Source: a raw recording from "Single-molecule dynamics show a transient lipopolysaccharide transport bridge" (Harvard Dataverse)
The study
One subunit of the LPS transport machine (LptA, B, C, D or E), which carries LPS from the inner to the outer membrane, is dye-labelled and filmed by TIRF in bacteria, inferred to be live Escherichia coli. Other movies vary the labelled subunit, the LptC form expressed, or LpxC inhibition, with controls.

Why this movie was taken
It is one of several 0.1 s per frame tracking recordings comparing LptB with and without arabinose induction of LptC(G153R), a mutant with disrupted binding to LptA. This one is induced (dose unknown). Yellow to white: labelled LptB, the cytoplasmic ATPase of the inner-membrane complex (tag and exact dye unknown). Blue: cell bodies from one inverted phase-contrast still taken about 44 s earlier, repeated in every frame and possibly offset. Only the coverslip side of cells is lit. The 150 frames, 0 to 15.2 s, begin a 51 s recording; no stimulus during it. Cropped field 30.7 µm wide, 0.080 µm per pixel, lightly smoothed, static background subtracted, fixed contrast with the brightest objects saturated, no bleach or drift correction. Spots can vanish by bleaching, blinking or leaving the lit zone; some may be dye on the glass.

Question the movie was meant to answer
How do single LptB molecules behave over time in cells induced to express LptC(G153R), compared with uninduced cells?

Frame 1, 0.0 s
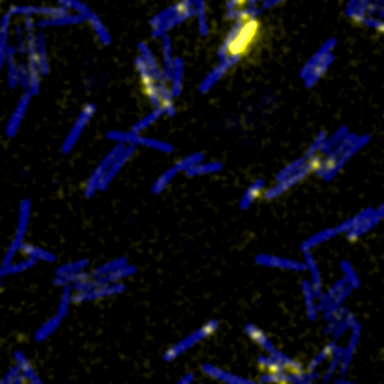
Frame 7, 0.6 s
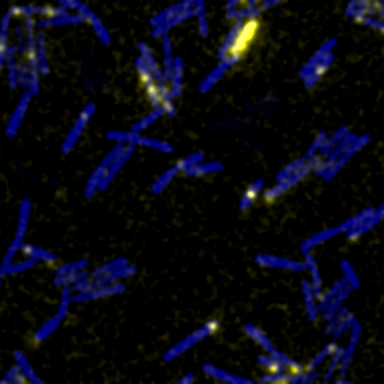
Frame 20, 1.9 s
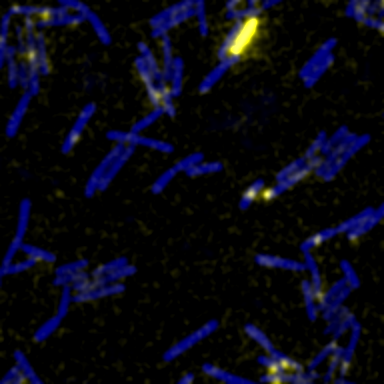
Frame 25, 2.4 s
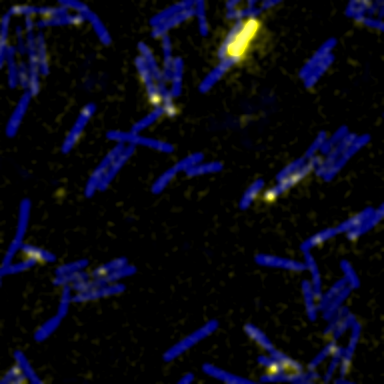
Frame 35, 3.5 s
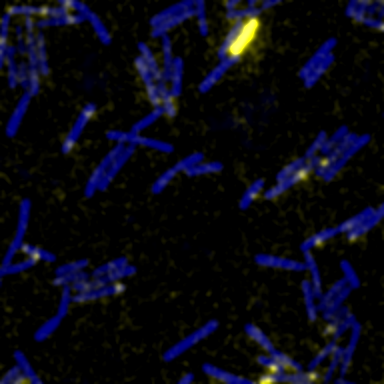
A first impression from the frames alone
With LptC(G153R) induced, the nearly still LptB class is scarce and followed LptB creeps. Frames show most followed LptB shifting by about half a micrometre over a second or more while staying visible. My earlier scoring gave about 0.03 µm² per second. It also gave about 6 to 9% nearly still 0.8 s stretches in four induced fields, this one included, against about 28 to 31% in two uninduced fields. If stillness reports an LptA bridge to the outer membrane, the mutant removes most bridged complexes. The creep is also slower than the published TatA value (0.13), so losing the bridge may not leave LptB as an ordinary fast inner-membrane protein. Inference: the unbridged LptB2FGC complex may be slowed by partial tethers, wall contacts or LPS-loaded surroundings.

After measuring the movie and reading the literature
Mutant LptC: fewer still LptB, slower roaming LptB
In all four films of E. coli induced to make an LptC mutant that grips LptA poorly, a smaller share of tracked LptB transporters stood still and the moving ones were slower than in both uninduced films, but the needed controls were not available, so the cause is unknown.

The deciding controls (wild-type LptC overexpression, arabinose alone, more uninduced fields) could not be run, so what follows is a contrast of four induced with two uninduced fields, not a mechanism.

LptB powers the inner-membrane end of the bridge that carries lipopolysaccharide to the outer membrane; bridged, it should be nearly still. The first reader reported that inducing LptC(G153R), which grips LptA poorly, makes still LptB scarce and leaves the rest creeping. I retracked all six fields with one pipeline, calibrated on simulated molecules.

The still share of 0.8 s stretches is 0.4-8% in four of four induced fields and 13-24% in two of two uninduced fields. Several counts speak against a firm reading. In the main movie 13 of 20 still stretches come from one spot, bootstrap intervals overlap, the conditions overlap when counted by track, and still stretches per area of cell are equal. The share falls because induced fields contain more tracked moving molecules. Since labelling and crops differ, dilution of a constant set of immobile spots is not excluded.

The creep is seen: in the main movie the median one-second displacement is 0.28 µm, and single molecules moved 0.54 µm in the isolated narrow cell and 1.04 µm at the fan base. At the third named place my search recovered no moving track. Comparison with TatA is weak because this tracking reads a true 0.12 as about 0.08; the uninduced fields are the fair reference.

Against that reference, LptB in tracks without still stretches is slower in all four induced fields (0.041-0.045 against 0.075-0.076 µm²/s as read). The direction survives isolation, brightness, gate and axis tests and a same-day comparison. The size does not: it is 1.4-1.6 fold with a tighter link gate and only 1.1-1.6 fold in a two-component fit. The small block p value (2e-9) ignores that blocks share fields; by field the best possible p is 1/15. Projection, exposure blur and smoothing bias absolute values but are shared by both conditions.

Simulation places induced cells near one population of about 0.06, somewhat broader than ideal, and uninduced cells closer to a faster pool with lasting stops, though no simulated mixture fits exactly.

A smaller bridged share is a reasonable inference and presumably the purpose of the source's Figure 2c, which could not be opened. A slower moving pool is not predicted by loss of a tether. Nearest opened work shows a colicin bridge immobilising TolA and its loss restoring motion (PMC5852019). The slower pool is what remains possibly new, with general arabinose or overexpression effects an equally live cause.

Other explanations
1. General effect of arabinose or of overexpressing any LptC. Not testable here. About 30%.
2. Field sampling: only 4 versus 2 spot-rich crops. About 15% for the speed difference, 25% for the still fraction.
3. Brief LptA or wall contacts. The one model run with frequent stops (true D 0.12, about 0.2 s stops) gives 19% short still windows against 2-7% seen in induced fields. Contacts much shorter than a frame, or a mixture of slow and fast species, were not excluded. About 20%.
4. Tracking or labelling density. Induced fields have more windows per cell area. Isolation, gate, threshold and brightness tests keep the direction but the smaller gate shrinks the gap. About 10% for the whole effect; likely part of its size.
5. Dilution for the still fraction: a constant set of immobile objects per cell area under a larger tracked pool. Supported by equal still windows per area. Most still spots lie on cell outlines, so dye on bare glass is not enough; aggregates or bound dye in cells remain possible. About 30%.

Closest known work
Nearest paper opened: PMC5852019 (passages read). A colicin-made transenvelope bridge restricts TolA to outer-membrane-like mobility, and breaking it restores free motion. Same logic for stillness; different protein. Left as new: a slower moving pool when the bridge joint is impaired, not found in the passages read.
PMC10842706 (source, could not be opened): presumably reports the still-fraction change, perhaps the speeds too.
PMC4276291 (passages read): protein diffusion in the E. coli membrane insensitive to several lipid changes; argues against simple fluidity explanations.
PMC8727689 (passages read): blocked transport makes LPS accumulate in the inner membrane; no diffusion data in the passages read.
PMC5147803 (opening only): confined TonB and FepA tracking; no Lpt.
PMC12498426 and PMC11458178, passages read: cite the source, no live LptB diffusion there. PMC9972910 and PMC13742822: no match.

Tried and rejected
Crowding and wrong links as the whole cause of the speed gap: direction survives isolation filters and 0.32-0.64 µm gates, but the gap shrinks at 0.32 µm. Brightness and time strata: direction persists. Exclusion of still tracks as the cause: all tracks together still differ, by less. Frequent 0.2 s stops: short-window fraction does not fit. Drift, duplicates: too small or absent. TatA as reference: set aside, because read D is biased low and the TatA value was not checked in print. 
Raw-data handling: one lit side flattens curved cells, a 0.1 s exposure blurs, smoothing and clipping affect localisation, crops are spot-rich, and only the first 15 s of 51 s is seen. These bias absolute D and hide stops ending after the excerpt. They are shared by both conditions and should not alone create the contrast, but crop choice and labelling density differ and could alter the still fraction.

